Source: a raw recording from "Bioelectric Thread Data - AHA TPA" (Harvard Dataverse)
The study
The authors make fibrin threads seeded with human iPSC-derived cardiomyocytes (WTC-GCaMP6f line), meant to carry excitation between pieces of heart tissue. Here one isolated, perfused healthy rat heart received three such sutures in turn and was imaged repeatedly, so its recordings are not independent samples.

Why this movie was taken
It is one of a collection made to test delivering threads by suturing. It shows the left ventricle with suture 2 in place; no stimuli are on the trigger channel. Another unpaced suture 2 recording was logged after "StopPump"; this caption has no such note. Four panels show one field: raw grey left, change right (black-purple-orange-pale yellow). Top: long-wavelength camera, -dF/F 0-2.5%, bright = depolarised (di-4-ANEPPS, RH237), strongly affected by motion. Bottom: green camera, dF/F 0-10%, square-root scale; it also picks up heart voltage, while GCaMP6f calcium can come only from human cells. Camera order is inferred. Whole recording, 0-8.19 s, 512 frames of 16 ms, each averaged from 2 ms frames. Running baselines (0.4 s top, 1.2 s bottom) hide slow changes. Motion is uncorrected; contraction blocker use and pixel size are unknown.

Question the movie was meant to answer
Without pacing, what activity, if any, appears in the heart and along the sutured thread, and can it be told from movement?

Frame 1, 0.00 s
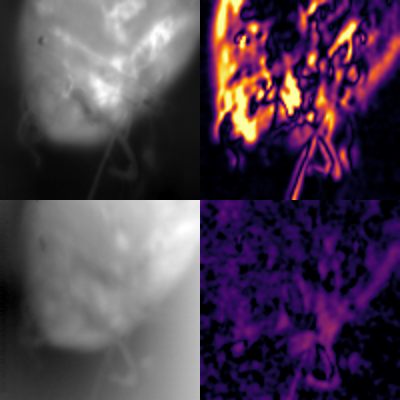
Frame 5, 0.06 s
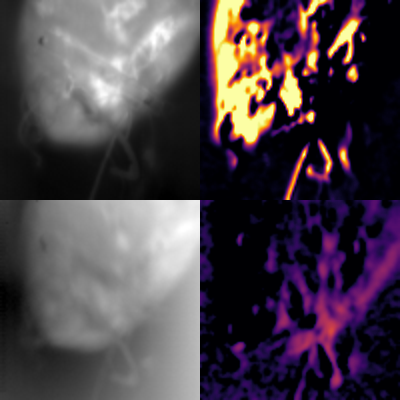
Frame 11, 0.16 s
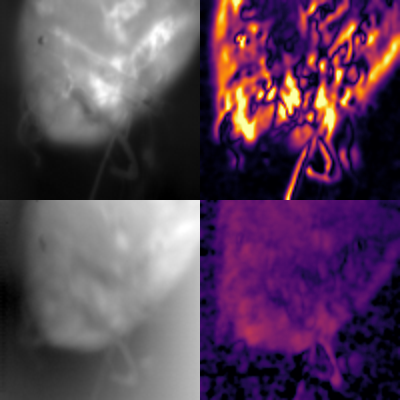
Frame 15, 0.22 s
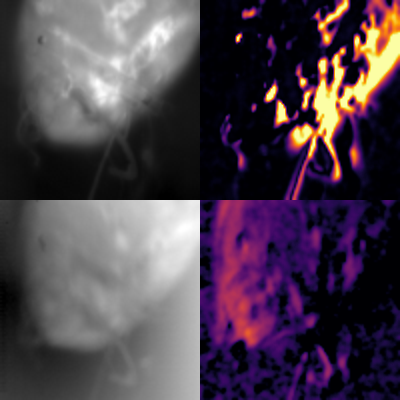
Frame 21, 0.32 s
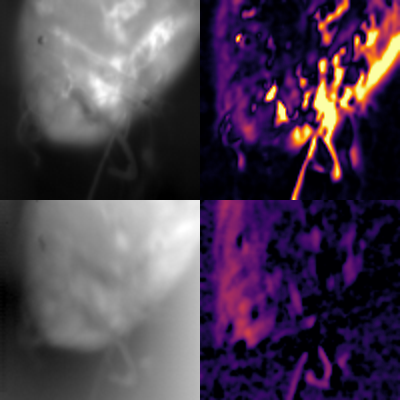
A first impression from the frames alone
The swing waxes and wanes as if a heartbeat-driven motion were beating against a faster natural swing mode. Seen in the kymograph: swing size is large near 0.25, 2.5-2.8, 4.2-4.6, 5.8-6.1 and 7.8-8.1 s, and small near 3.5 and 6.5-7.1 s, so strong phases recur about every 1.5-2.4 s. Spacing changes too: about 0.28-0.32 s in the 4.6-6.4 s run, but near 0.46-0.48 s across the weak stretches around 0.85 and 6.6 s, where the phase seems to slip. Inference: two oscillations are adding. The heartbeat is 0.362 s and the sister recording swung mainly at about 0.30 s, which would beat every 1.7-1.8 s, close to the envelope. The notes call the swing irregular; this would make it largely predictable, with contraction as periodic drive and the hanging heart as a lightly damped resonator. Envelope spacing is uneven and the slip at 1.9-2.1 s adds a kick, so two pure tones are not the whole story.

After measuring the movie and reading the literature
Hanging heart swings partly out of step
This isolated rat heart swings from its mount like a small pendulum whose swing grows and shrinks every second or two; the swing is only partly tied to the heartbeat, and what makes it wax and wane is not settled.

The heart in this movie hangs and swings. Raw-frame tracking, checked with an injected shift and by agreement of two cameras, confirms the reader's description. The sideways swing is strong at the start and near 2.7, 4.6, 6.1 and 7.8 s, weak near 3.3 and 6.6 s, and gains about one cycle on a regular heartbeat between 4.7 and 6.4 s.

In 4 of 4 swinging movies the motion is almost entirely one rigid rotation about a point above the field, growing toward the apex in the two where that was mapped. In 1 movie, 004, before suturing, it decays smoothly at 2.65 Hz with a quality factor near 24 while the ventricle beats at 3.21 Hz. That much is seen: this heart can ring at its own frequency, then slower than its beat.

The reader proposed a faster natural mode beating against the heartbeat. A faster component is present in 2 of 2 suture 2 movies, at 3.45 and 3.31 Hz, with matching geometry. Heart locking is real here (R2 0.29, null maximum 0.15) but absent in the second half of 010 (0.00). Heartbeat plus 3.45 Hz covers about half of the swing and follows the envelope poorly, although it is nearly the best pair of tones for this movie. A false beat train can fit better than the real one, and the swing cannot be predicted 2 s ahead. So "largely predictable" is not supported.

I prefer two natural swing directions stirred irregularly, at about 40%. In 010 the best pair is 2.48 and 3.35 Hz, without the heartbeat, and the slower tone changes image size more per unit of sway (1.70 +/- 0.53 against 0.37 +/- 0.22). This is not firm. A single randomly shaken resonator with the damping of 004 reaches the same two-tone fit in 10-19% of simulations, the size test is inconclusive in this movie, and the clean slow swing in 004 shows little size change. One shaken mode (28%), the reader's version (20%) and a pump, drip or table tone (10%) remain. "StopPump" preceded 010, where the tone persists, but which pump stopped is not stated.

No source paper was found and the record does not report this. Passages read in papers on imaging contracting hearts treat motion as something to track or remove and contain no swing analysis. The value is practical: motion here can have its own rhythm near the heart rate. It says nothing about the human cells or conduction along the thread, and rests on one heart.

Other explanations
(a) One lightly damped mode shaken by irregular disturbances, with some heartbeat locking: about 28%. For: simulations; a heart tone plus a noise-driven 3.35 Hz resonator puts the envelope within 0.1 Hz of 0.60 in 28-71% of runs (2.9 Hz: 5-24%); a vertical shift of about 0.6 px near 1.7-2.1 s. Against: different size change of slow and fast tones in 010, about 2 SE.
(b) The reader's version, heartbeat beating against one faster mode: about 20%. For: x is heart-locked in 009 (R2 0.29 v null max 0.15) and a 3.45 Hz peak exists; 0.595 Hz is close to 3.35-2.77, though any two peaks give their own difference. In 009's second half, heart + 3.35 Hz (R2 0.52) beats 2.49 + 3.31 Hz (0.37), and over the whole of 009 heart + 3.45 Hz is nearly the best free pair (2.78 + 3.45), which counts against my reading there. Against: R2 only 0.52 and envelope correlation 0.36; 3.45 Hz is weak in the first half; true beats fit a driven oscillator at R2 0.50, and 5 of 21 false trains fit better by more than 0.02, best 0.63; prediction of the next 2 s fails; in 010 locking is 0.11 (null max 0.33), 0.38 in the first half and 0.00 in the second.
(c) Pump, drip or table vibration near 3.3 Hz: about 10%. For: tone phase is steady within about 30 degrees in 010 and 60 in 009; weak 3.3-3.5 Hz traces in 005 and 007. Against: it persists after "StopPump" (which pump is not stated); frequency differs between movies. Not excluded.
(d) An independent atrial rhythm tugging the heart: about 2%; atria not identifiable, and green voltage in 009 shows only the beat and its harmonics.

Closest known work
Nearest opened: PMC6224482 (keyword passages only): same Lucas-Kanade-type tracking of rigid and non-rigid heart motion in optical mapping; no match for swing or pendulum. PMC10952556 (keyword passages only): same motion-artefact problem; no match for swing, pendulum or oscillation. PMC7264405 (keyword only): beating v blebbistatin hearts, no match. PMC3714094 (keyword only): electrical alternans, cites a 'swinging heart' report; a freely moving heart, but in pericardial effusion. Not opened: PMC13637599, PMC3259127 (clinical swinging heart), PMC4512151 (pendulum clocks). Left as new: only the measured swing frequency and damping of one mounted rat heart beside its heart rate.

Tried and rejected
Beat-driven damped oscillator with and without one kick (R2 0.49 and 0.60; a comb at 0.92 of heart rate gave 0.61). Windowed forced-oscillator regression gave drifting frequency and unphysical negative damping. Inferred-force spectra depend on the assumed natural frequency. Two-tone R2 0.93 in 010 was first taken as strong evidence for two modes; the single-resonator null makes it weak. The first dilation ratio (about 7-fold in half a record) was replaced by the contraction-corrected whole-record values with errors. Greedy four-tone fits are description only, since 8 s resolves about 0.12 Hz. Movies 003, 004, 005 and 007 (2-4 s) are too short to separate 2.5 from 2.77 Hz.

